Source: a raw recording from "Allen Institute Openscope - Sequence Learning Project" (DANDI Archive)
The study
Head-fixed mice on a running wheel passively watch three 2 s natural movie clips (A, B, C) while two-photon microscopy images four visual cortical areas at two depths each. Random-order sessions come before and after training in the fixed order A-B-C. The collection was made to ask whether cortical neurons come to predict a learned sequence, and whether this is common to several areas.

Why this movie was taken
It samples a training session (repeats 256-266 of 500; one earlier training session), 26 min in. Awake female mouse 688426, 146 days old, Cux2-CreERT2;Camk2a-tTA;Ai93: GCaMP6f in upper-layer excitatory neurons brightens when a cell fires. Area PM, 277 µm deep, single plane. Left: fluorescence, fixed contrast. Right: the same field as dF/F against each pixel's median in this clip, 0% black to +45% white; flickering speckle is noise. 142 frames over 59.32 s (about 0.42 s apart), 4 raw frames averaged each, smoothed, motion-corrected by the authors; 1.2 µm per pixel. Clips run back to back: A at -1.2 s, B 0.8, C 2.8, then every 6 s. Running, mean cm/s per 3 s: 11 25 0 0 4 11 8 0 0 0 21 22 26 22 1 0 0 0 1 23.

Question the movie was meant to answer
Which cells, if any, change brightness, when, and is this related to clip or running?

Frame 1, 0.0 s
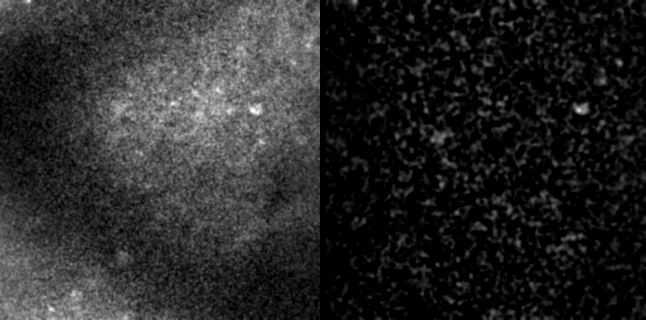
This is a thin plane of the higher visual area PM, 277 µm down, probably in deep layer 2/3 or near layer 4. Cux2-lineage excitatory neurons here carry GCaMP6f. When such a cell spikes, calcium enters through voltage-gated channels, binds the sensor and brightens the soma, then is cleared over roughly a second, so each flash is a slow trace of a spike burst. These neurons combine visual input with local recurrent, feedback and neuromodulatory signals, and in mouse visual cortex running often changes their gain. A cell driven by a clip should return at the same phase of each 6 s cycle; one driven by running should follow the irregular bouts.

The mouse is running moderately, and clip A has been on for 1.2 s. One compact, soma-sized source in the better-lit tissue stands clearly above its own median, by about 23%, so this neuron has probably fired within the last second or so, though its onset preceded the film. Two fainter patches elsewhere in the haze are only marginally above noise. Most of the labelled population is quiet or below detection, within a haze probably from neuropil and out-of-focus cells. The broad dark band is probably the shadow of an overlying vessel, where activity could be missed. A single moment cannot separate clip from running.

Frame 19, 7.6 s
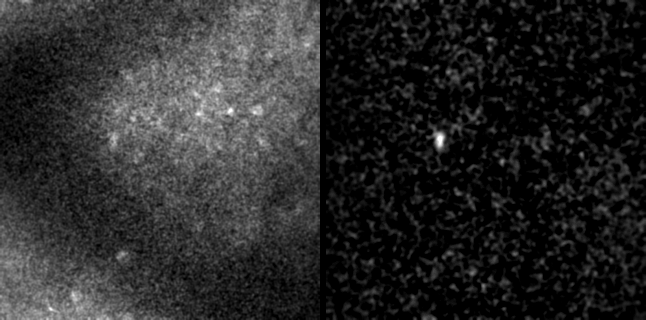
Firing stays sparse and passes between individual neurons, each active for about one to two seconds. One soma begins to brighten at 0.8 s, just as clip A gives way to B, peaks at 1.3 s and is fading by 1.7 s; it rises too early for clip B to be a likely trigger. Another bursts by 2.1 s and stays bright to 3.4 s, while a broader patch beyond the vessel shadow brightens from 2.5 s. At 3.4 s, 0.6 s into clip C, a haze neuron visible at rest rises briefly and weakly. No soma is strong from 3.8 to 5.0 s, although this is the fastest running.

At 5.5 s, 0.7 s into clip A, the neuron already active at 0.0 s becomes bright, and it stays so through 6.7 s, across the mouse's change from fast running to rest. A second haze neuron flashes with it at 5.5 s, and two more have joined by 6.3 s. The first neuron has now been active in both A clips, so A is a candidate driver; two cycles cannot exclude coincidence. By 7.6 s it has faded, as expected once calcium is cleared, and a different cell is active in clip B, where one of the initial faint patches lay. The 1.3 s cell is not visible here at a similar phase, so it may be unreliable or unrelated to the clip.

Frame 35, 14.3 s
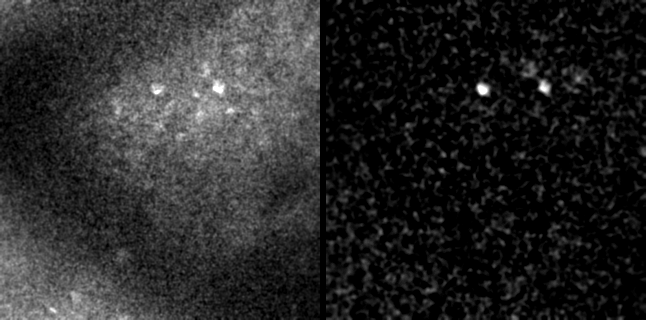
Firing thins while the mouse rests, then two neurons become strongly active together late in clip B. The clip B cell seen at 7.6 s peaks at 8.0 s and has almost returned to baseline by 8.8 s; another haze soma rises weakly at 8.4 s, 1.6 s into B. Clip C then brings one clear transient: a neuron in the far corner of the field rises from 9.7 s, peaks about 37% above its median at 10.1 s and is fading by 10.5 s, with the mouse still. Stillness therefore does not silence every cell.

In clip A, the haze neuron that flashed at 5.5 s rises again, weakly, at 11.8 to 12.2 s. The main clip A candidate gains only about 10%, close to noise, so its response, if real, is unreliable.

By 13.5 s, 0.7 s into clip B, the soma that rose weakly in clip C at 3.4 s has begun to brighten, and at 14.3 s it is strong. A second soma joins it, rising from 13.9 s at the site of the weak 8.4 s signal, at a similar late phase of B. For that second cell, late-clip B input is a possible driver; movement beginning again (this bin averages 4 cm/s) or chance could also explain the pairing.

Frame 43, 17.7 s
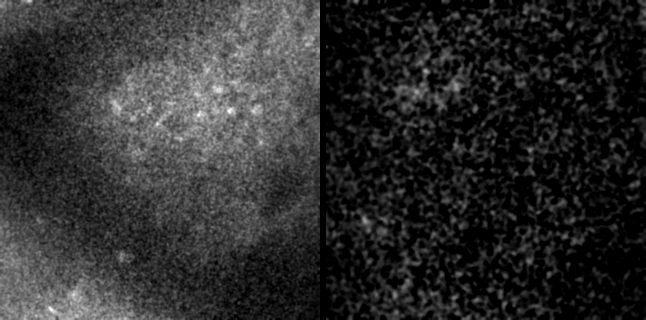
The pair active in late clip B separates: one neuron falls silent while the other fires a new burst at the start of clip C. The first is fading at 14.7 s and nearly gone by 15.6 s. Its partner is close to baseline by 14.7 s, then passes the display limit by 15.1 s, 0.3 s into C, and stays bright through 16.0 s before dropping. A lingering calcium tail cannot explain that rebound. The same soma rose weakly 0.6 s into the first clip C, so C is a candidate driver, but it stayed silent in the C clip at rest from 8.8 s; running, or chance, may decide whether it responds. A second source about 26 µm away is weakly active beside it from 15.6 to 16.4 s, which could reflect shared input.

At 16.4 s another neuron, far from the pair, flashes and is nearly gone by 16.8 s. At 17.7 s, 0.9 s into clip A, no soma stands out. A faint, diffuse rise over the haze may be neuropil input, or tissue movement as the mouse runs (about 11 cm/s). Activity remains sparse.

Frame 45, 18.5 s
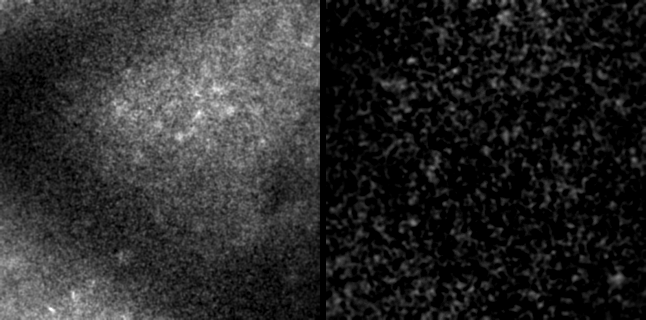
The visible population stays nearly silent through late clip A, with no neuron showing a clear calcium transient while the mouse runs moderately (this bin averages 8 cm/s). The neuron proposed as a clip A responder is not active 1.3 or 1.7 s into the clip, around the phase where it was bright at 0.0 and 6.3 s. It has now been seen bright in two of four presentations, with no clear response in the last two, so a dependable late-clip A response looks unlikely. Behavioural state could gate it, but it was active both at rest and during running.

The diffuse rise moves rather than simply ending: where it was strongest it falls from about 9% at 17.7 s to 5% at 18.1 s, while another part of the haze rises to about 7%, and most of it has faded by 18.5 s. Resting structures keep nearly the same sharpness, so brief neuropil input reported by GCaMP6f is a reasonable reading, although a small tissue movement during running cannot be excluded. A faint soma-sized patch in the dim tissue at 18.5 s may be a weak response, but it is barely above noise.

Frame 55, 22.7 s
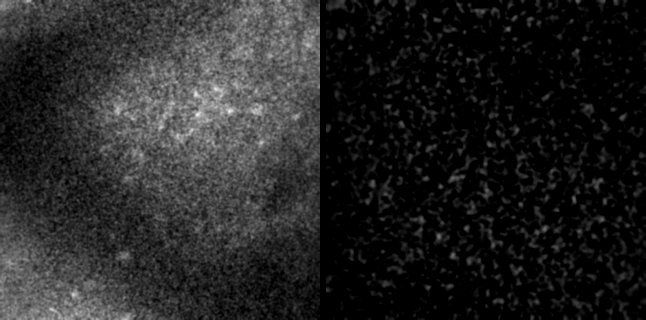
Clip B again coincides with firing in the haze neuron that was active late in the previous B, and clip C then finds the population silent. This soma rises from 0.6 s into B, is about 36% above its median at 1.0 s, peaks near 50% at 1.4 s and is declining by 1.8 s. It burst at 14.3 s, 1.5 s into the previous B, and rose weakly 1.6 s into the B before that, so it is now the best candidate for a late-clip B response, although it gave none in the first B. A broad patch beyond the vessel shadow also starts rising 0.6 s into B, peaks at 1.0 s and is gone by 1.8 s. It is wider than one soma, so it probably combines a cell with its dendrites, several cells or local neuropil. Weaker soma-sized sources join at scattered sites by 1.8 s.

By 21.5 s nearly all have faded, within GCaMP6f's clearance time, and no soma stands out through 22.7 s, the end of clip C. The neuron that burst in the previous C is also silent. The mouse slows from 8 to 0 cm/s around this silencing, so stopping could contribute, although cells have fired in B and C at rest.

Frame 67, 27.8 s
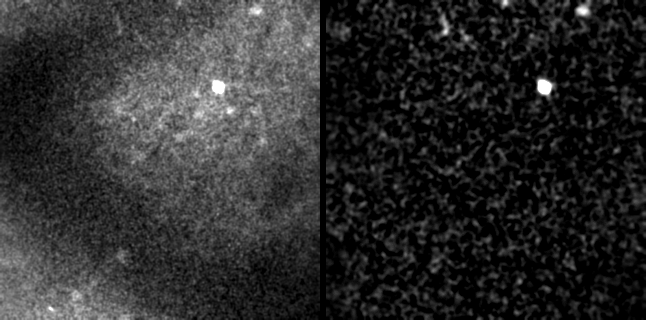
Two neurons seen before each fire again, in their earlier clips, during a spell of stillness, so running is not needed for strong activity here. The first is the clip A candidate. It is bright by 23.6 s, 0.8 s into A, stays near 50% above its median at 24.0 s, has halved by 24.4 s and is near baseline by 25.2 s, as expected after a short burst. It has now been active in three of five A presentations, starting 0.7 to 0.8 s into the clip in the two where the onset was filmed.

No soma stands out in clip B; the late-B candidate is silent, so its response is unreliable.

At 27.3 s, 0.5 s into clip C, the second neuron has brightened, and at 27.8 s it is beyond the display limit, having been quiet at 26.9 s. It is the soma that burst at the start of C at 15.1 s and rose weakly 0.6 s into C at 3.4 s, but missed two other C clips. Another soma-sized source and a thin, dendrite-like process also brighten near the edge of the field, with a weak diffuse rise. Resting structures look slightly sharper at 27.8 s, so a small depth shift may have helped reveal them, but it is too small to explain the intense, isolated soma.

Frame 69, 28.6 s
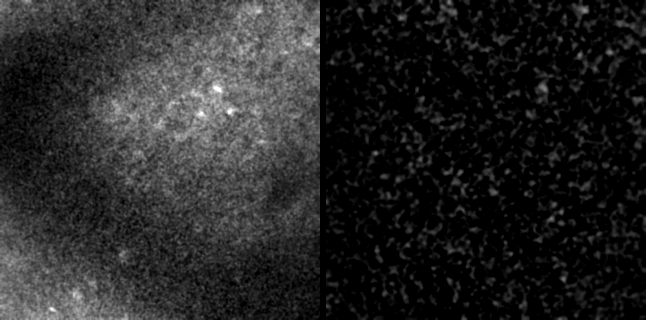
The active neuron stops firing, or nearly so, and clears its calcium while the mouse stays still and clip C runs to its end. Its soma, strongly bright 1.0 s into C, is still above the display limit but smaller at 28.2 s and only marginally above baseline at 28.6 s. That fall over about 0.8 s fits GCaMP6f decay after a short burst, with no sign of renewed spiking. A small structure at this site remains visible at rest, so the cell has probably not left the plane.

The source near the field edge fades almost in parallel, while the thin process and weak diffuse rise have largely gone by 28.2 s. Thin dendrites can clear calcium faster than somata, but a brief depth shift ending would also remove them. The somata outlast it, which supports real spiking there. No new neuron is recruited, so this was a brief event rather than the start of sustained clip C activity.

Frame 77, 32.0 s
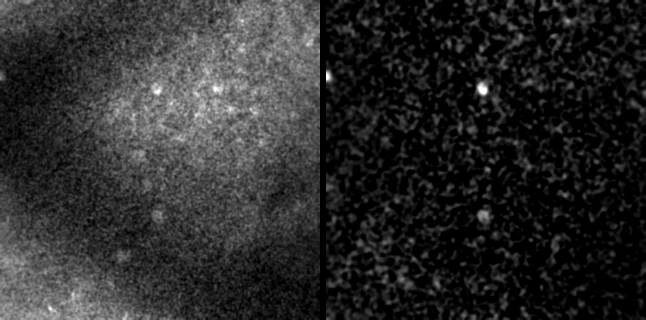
The late-B candidate neuron fires again as the mouse goes from stillness to fast running (this bin averages 21 cm/s). The clip C cell reaches baseline by 29.0 s, confirming a short burst. Near the opposite flank of the haze from the vessel shadow, one neuron brightens modestly (about 23%) at 30.3 s, 1.5 s into clip A, and is fading by 30.7 s; it had also risen weakly 1.6 s into A at 0.4 s. The main clip A candidate gives no clear response.

Clip B then brings stronger activity. A soma in the dim tissue is weakly active from 0.3 s, and by 0.8 s a source in the shadow at the field edge is bright. By 1.2 s a third neuron, in the haze, has gone from near baseline to strongly active. This is the soma that fired 1.0 to 1.8 s into B at 14.3 and 20.2 s, and the soma in the dim tissue rose late in that same B at 20.6 s. Their return in the same clip favours a visual drive, though the haze neuron has responded strongly in only three of six B clips.

Clip B and running onset coincide here, but the haze neuron's earlier bursts came at 4 to 8 cm/s, so fast running is not required.

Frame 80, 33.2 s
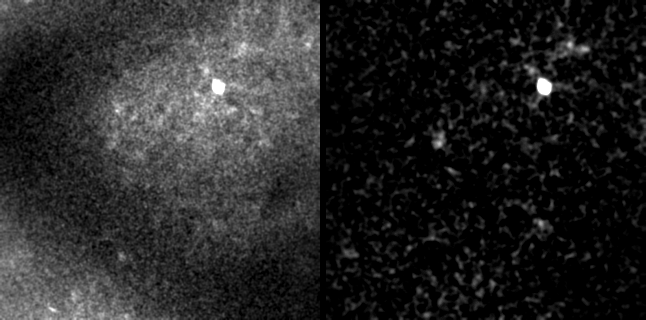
Activity passes from the late-B neuron to the clip C neuron as B gives way to C during fast running. The haze neuron active at 32.0 s stays bright at 32.4 s, weakens by 32.8 s and has cleared by 33.2 s, as GCaMP6f would after a short burst. The field-edge source halves by 32.4 s and is at baseline by 32.8 s, and the weak soma in the dim tissue fades over the same time, all consistent with calcium clearance.

At 32.8 s, as C begins, two weaker somata brighten, one of them about 26 µm from the clip C neuron, and by 33.2 s both are fading. In that same 0.4 s the clip C neuron goes from near baseline to far above the display limit, one of the strongest transients so far. It is the soma that burst 0.3 to 0.5 s into C at 15.1 and 27.3 s, so it has now fired strongly in three of six C clips and weakly in a fourth, always within the first second. One of those bursts came at rest and this one at over 20 cm/s, so early clip C input is a better explanation than running, which may still affect how often it responds.

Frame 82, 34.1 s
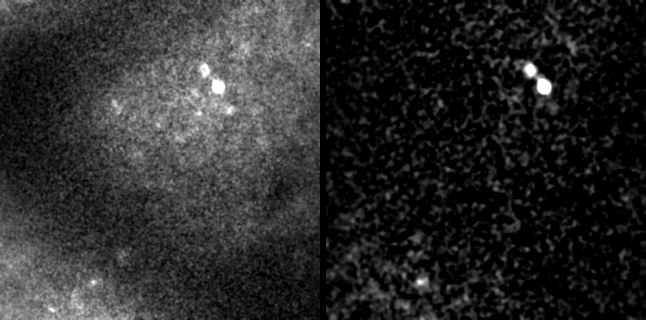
A second neuron joins the clip C neuron midway through the clip, so two close neighbours are now strongly active together during fast running (this bin averages 22 cm/s). The first soma stays above the display limit from 0.4 to 1.3 s into C. It may have kept spiking, but calcium left from a large burst could also hold a saturated signal there.

Its neighbour, about 26 µm away, brightened modestly as C began, had faded to under 10% by 33.7 s, then jumps to more than 40% above its median by 34.1 s, suggesting a separate, later burst. A source here was also weakly active beside the first neuron in clip C at 15.6 to 16.4 s, so this is the second joint episode. Shared input or a local connection could explain the pairing, but this movie cannot tell them apart. Resting structures do not sharpen between 33.7 and 34.1 s, so a depth shift is unlikely to have made the jump.

Weaker activity does not last: a weak patch that appeared in early C peaks at 33.7 s and fades, while a soma beyond the vessel shadow brightens by 34.1 s.

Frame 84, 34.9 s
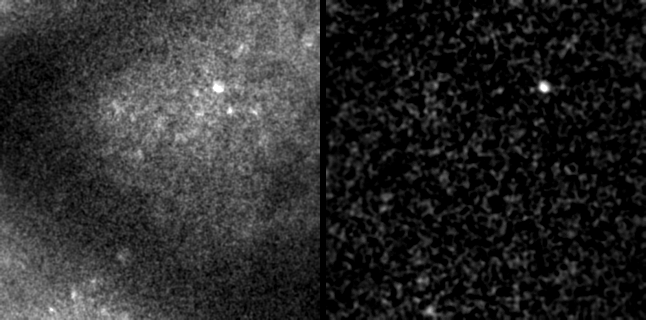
The pair's firing winds down at different rates as clip C ends. The neighbour that jumped at 34.1 s drops to about a third of its peak by 34.5 s and is at baseline by 34.9 s, while the first neuron stays well above its median and its signal shrinks through 34.9 s, 0.1 s into clip A. That slower fall suggests a large calcium load being cleared after the burst, perhaps stretched by some later spikes, with no clear sign of renewed firing.

The neighbour's rise and fall, each mostly within about 0.4 s, fit a very short burst. Other cells here also lose half or more of their signal in 0.4 s, so the fall is not unusually fast for GCaMP6f and needs no movement to explain it.

The soma beyond the vessel shadow also loses most of its signal by 34.5 s. Only a weak source in that region, near the field edge, accompanies the first neuron as A begins, so continued fast running is not sustaining or spreading the activity.

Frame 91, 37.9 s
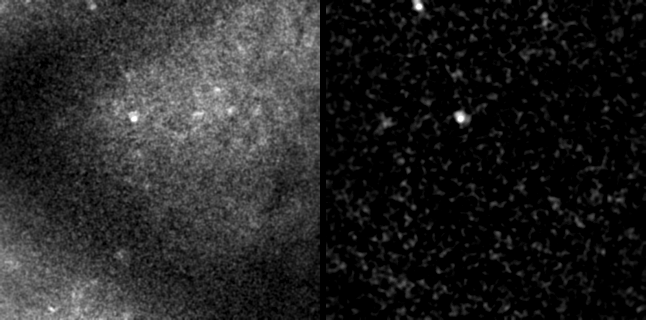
The population falls quiet through most of clip A, then fires sparsely again as clip B starts, while the mouse runs fast throughout (bins of 22 and 26 cm/s). The neuron active since early clip C keeps declining and is near baseline by 35.8 s, so it was clearing calcium, with no visible renewed firing. No soma stands out at 36.2 s, and the clip A candidate stays silent.

By 37.0 s, 0.2 s into B, a source at the field edge is bright, and it stays so through 37.9 s. It was at baseline at 36.6 s, so its rise may have begun before B had any effect; its persistence favours real firing. In the haze near the vessel shadow, a neuron then jumps from undetectable to beyond the display limit by 37.4 s and is shrinking by 37.9 s, as after one vigorous burst. It has not fired in earlier B clips.

The neuron that fired in the previous B has not risen by 1.1 s into this one, so its drive is variable. Similar speed accompanied silence and firing, so running alone does not set the timing.

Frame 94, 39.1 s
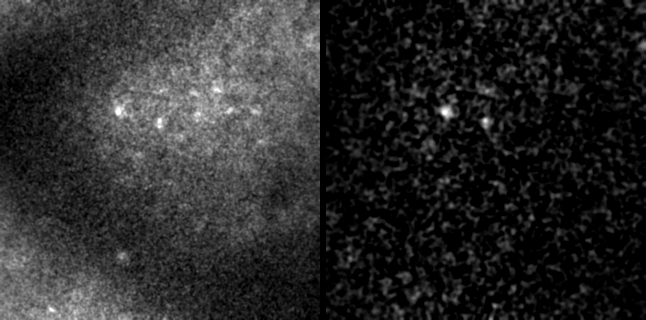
The late-B neuron fires weakly at the end of clip B, and two other neurons take over as C begins, with the mouse still running fast (bins of 26 and 22 cm/s). The haze neuron lit at 37.9 s falls from about 40% to 10% above its median by 38.3 s and is near baseline by 38.7 s, so its burst is over. The drop is fast but possible for GCaMP6f after a short burst; resting structures are slightly soft at both 37.9 and 38.3 s, so a new depth shift does not explain it. The field-edge source has also gone by 38.7 s.

At 38.7 s, 1.9 s into B, the neuron that fired late in B at 14.3, 20.2 and 32.0 s appears as a weak ring, the shape expected when the sensor is excluded from the nucleus. Its late-B firing thus recurs, smaller and later. By 39.1 s, 0.3 s into C, two other somata in the haze have jumped 25 to 30% above their medians, which suggests new spiking, with a faint wider rise around them. They are not the neuron that burst in earlier C clips, which is still near baseline, so this does not repeat its clip C response.

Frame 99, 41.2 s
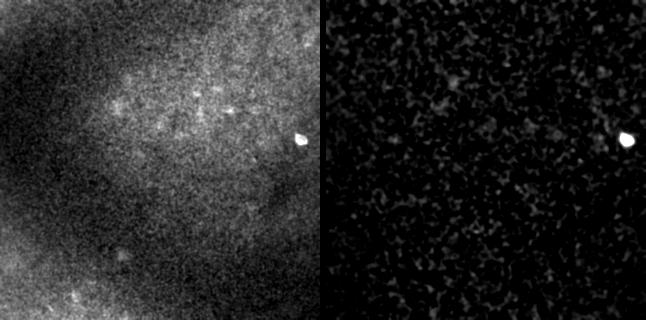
The clip C neuron answers weakly, then another neuron fires a vigorous burst just after clip A begins, during fast running (this bin averages 22 cm/s). The two haze somata that rose at 39.1 s are close to baseline by 39.5 s, as after a few spikes. At that moment, 0.7 s into C, the clip C neuron brightens modestly and has gone by 40.0 s. It has now risen in five of seven C clips, three of them strongly, so it is a real if variable candidate for a clip C response.

At 40.0 s, 1.2 s into C, a soma beyond the vessel shadow brightens, fades by 40.4 s and is nearly gone by 40.8 s. It lies about 35 µm from the soma that rose in that region at a similar phase at 34.1 s, so it is a different cell and not a repeated response.

By 41.2 s, 0.4 s into A, the soma near the outer flank of the haze goes from undetectable to about 90% above its median. It is the neuron that rose modestly in late A at 0.4 and 30.3 s. Other structures do not change comparably, so depth shift is an unlikely cause. A variable clip A drive is possible, but the phase differs from those events and most A clips left it silent.

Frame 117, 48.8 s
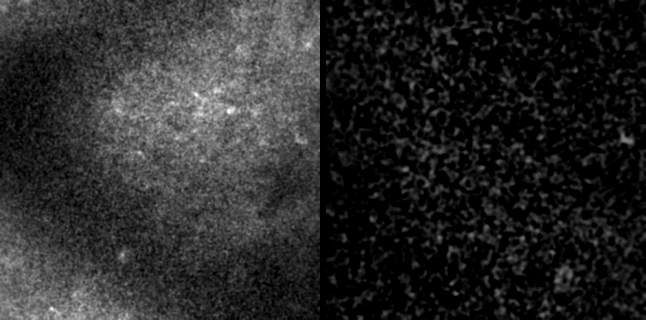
Firing becomes brief and scattered after the mouse stops running (22 cm/s in the previous bin, then 1 and 0), yet neurons linked to clips A and C still respond. The strong clip A neuron peaks near 97% at 41.6 s, has fallen by about half at 42.9 to 43.3 s and is at baseline by 43.8 s, as a large calcium load is cleared.

At 43.8 s, 1 s into B, two different somata are strongly active, one of them ring-like, with a weaker third in the dim tissue. The late-B neuron is not among them. The ring-like soma is fading at 45.0 s and fires a second burst at 45.4 s, 0.6 s into C, while the clip C neuron rises weakly at 45.4 to 45.9 s. At 46.3 s, 1.5 s into C, the neuron in the far corner is active; it also fired 0.9 to 1.7 s into C at rest at 10.1 s.

A source at the field edge appears at 46.7 s, before A starts, so A is not its trigger. At 47.5 to 48.0 s, 0.7 to 1.2 s into A, both clip A candidates brighten 20 to 30%, and the one from the previous A lingers to 48.8 s. Resting structures do not sharpen as they rise, so weak visual drive at rest is more likely than a depth shift.

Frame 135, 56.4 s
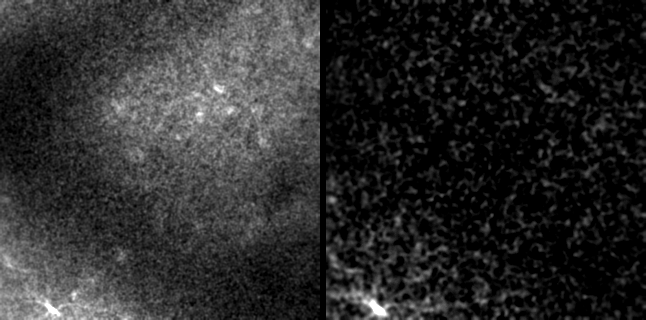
Firing is sparse through this still spell: the clip C neuron answers its clip again, and late in clip B another neuron fires a burst. One source still lit at 48.8 s, the neuron that burst in A at 41.2 s, rises again to about 30% at 49.2 s, 0.4 s into B, and is gone by 50.1 s. A broad patch at the field edge is active then, 1.3 s into B, and fades by 51.3 s.

At 51.7 s, 0.9 s into C, the clip C neuron is strongly active, together with a soma beyond the vessel shadow that flashes in that sample alone. This is the clip C neuron's seventh response in nine C clips, and strong although the mouse is at rest. In A, neither clip A candidate responds, so their link stays unreliable. In the next B the late-B neuron is silent, while the clip C neuron rises only weakly from 55.1 to 56.0 s.

Between 56.0 and 56.4 s, a cell beyond the vessel shadow goes from a small resting structure to far above the display limit, with thin processes and an 11% diffuse rise around it. Calcium in its dendrites and neighbouring neuropil could explain this. It comes near the change from rest to running (1, then 23 cm/s), so rising arousal could contribute.

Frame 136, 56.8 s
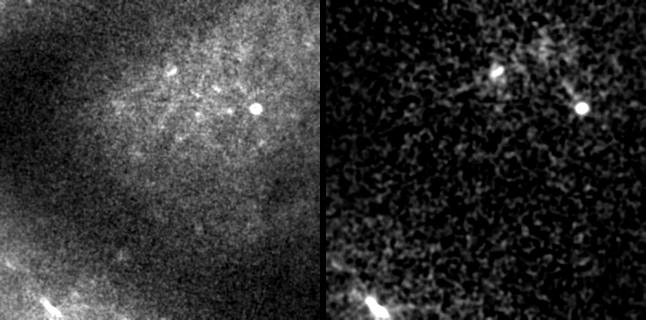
Firing spreads from one neuron to at least three widely separated ones just as clip B gives way to C. In the haze, a round soma goes from its median at 56.4 s to about 40% above it, with a short, probably dendritic process leading away. It is the main clip A candidate, active in A at 0.0, 5.5, 23.6 and 47.5 s, so clip A is not the only thing that can make it fire. A second soma, nearer the vessel shadow and not seen active before, rises about as much. Such compact jumps suggest new spike bursts. The cell beyond the shadow stays strongly active and its bright area lengthens, so it may have kept spiking, though residual calcium could sustain saturation.

C begins only at about this moment, so visual delay and GCaMP6f's rise time make it an unlikely trigger; late B input is possible. An arousal change around running onset (1, then 23 cm/s) could also recruit these cells together, and would explain why the clip A neuron fires outside its usual clip. A diffuse patch rises over part of the haze, as neuropil input or slight tissue movement would produce; neither would account for the saturated round soma.

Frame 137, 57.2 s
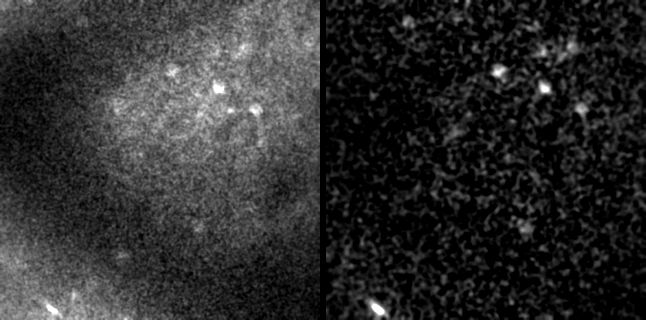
The clip C neuron fires as clip C begins and the mouse sets off running (1, then 23 cm/s), while those active in late B decline. Lying in the haze between the two somata lit at 56.8 s, it was near its median then and is strong by 57.2 s, 0.4 s into C. It has now risen in eight of ten C clips, strongly at 15.1, 27.3, 33.2, 51.7 and 57.2 s and weakly at 3.4, 39.5 and 45.9 s, nearly always within the first second. Two of the strong responses, at 27.3 and 51.7 s, came at rest, so running does not gate it. Both misses came with the mouse at rest or stopping, so running may still make responses more reliable.

The cell beyond the vessel shadow shrinks but stays saturated, and the soma nearer the shadow weakens slightly, as in calcium clearance. The round soma falls from about 40% to 23% above its median in 0.4 s, an ordinary rate for GCaMP6f after a short burst. Resting structures keep nearly the same sharpness across running onset, so tissue movement is not needed to explain these changes, though the new weak patches remain uncertain.

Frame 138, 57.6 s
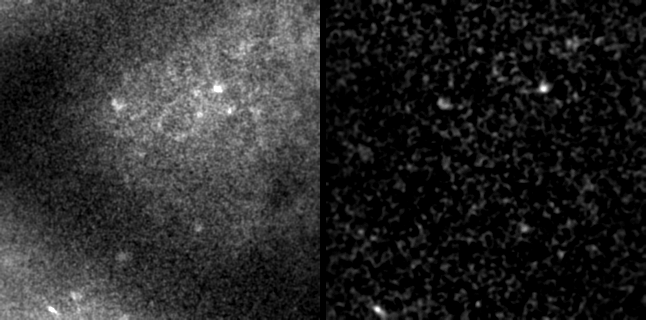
The group of neurons active around the B-to-C change keeps shrinking 0.8 s into clip C, although the mouse is now running fast (this bin averages 23 cm/s), so running is not sustaining their firing. The clip C neuron that lit at 57.2 s is still strongly bright over a smaller area, and the cell beyond the vessel shadow shrinks further. Both fit calcium clearance after a burst, without a visible second rise.

The soma nearer the shadow falls from about 30% to 10% above its median, and the fading round soma reaches baseline. Both had been declining since 56.8 s, and falls of this size within 0.4 s occur in other cells here, so clearance after short bursts is sufficient. Resting structures in the haze keep their contrast, which gives no sign of a depth shift at running onset and supports the joint recruitment at 56.8 s as real spiking.

One weak, crescent-shaped soma appears at the haze's shadow-side flank. A few spikes could explain it, but it was faintly visible before and is close to noise.

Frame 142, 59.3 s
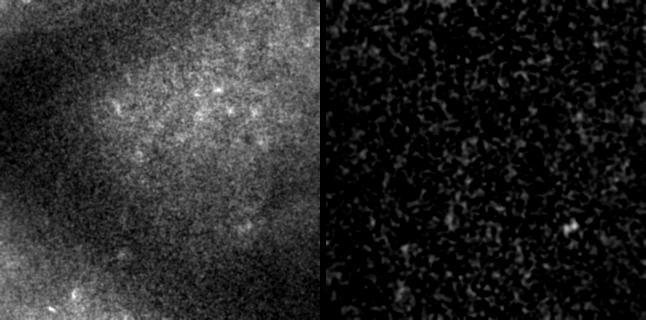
A neuron beyond the vessel shadow probably fires a vigorous spike burst late in clip C while the mouse runs fast. It goes from a faint resting structure at 57.6 s to nearly 40% above its median at 58.1 s, 1.3 s into C, holds that at 58.5 s, then shrinks and is near baseline by 59.3 s, as GCaMP6f would after one burst. Its previously active neighbour fades as it rises, and the clip C neuron in the haze clears by 58.5 s.

Somata in this region also rose 1.2 to 1.3 s into C at 34.1 and 40.0 s, but they lie about 27 and 14 µm from this one, far more than any residual movement. Three different cells have each fired once, so this is not a repeated response of one neuron.

By 59.3 s, 0.5 s into A, only a weak soma in the dim tissue is active. Across the minute, firing is sparse and variable. One haze neuron has favoured early clip C in eight of ten cycles and another late clip B in five, two of those weakly, while no cell clearly follows running. The clip order never changes, so the movie cannot separate the clip itself from its place in the sequence.

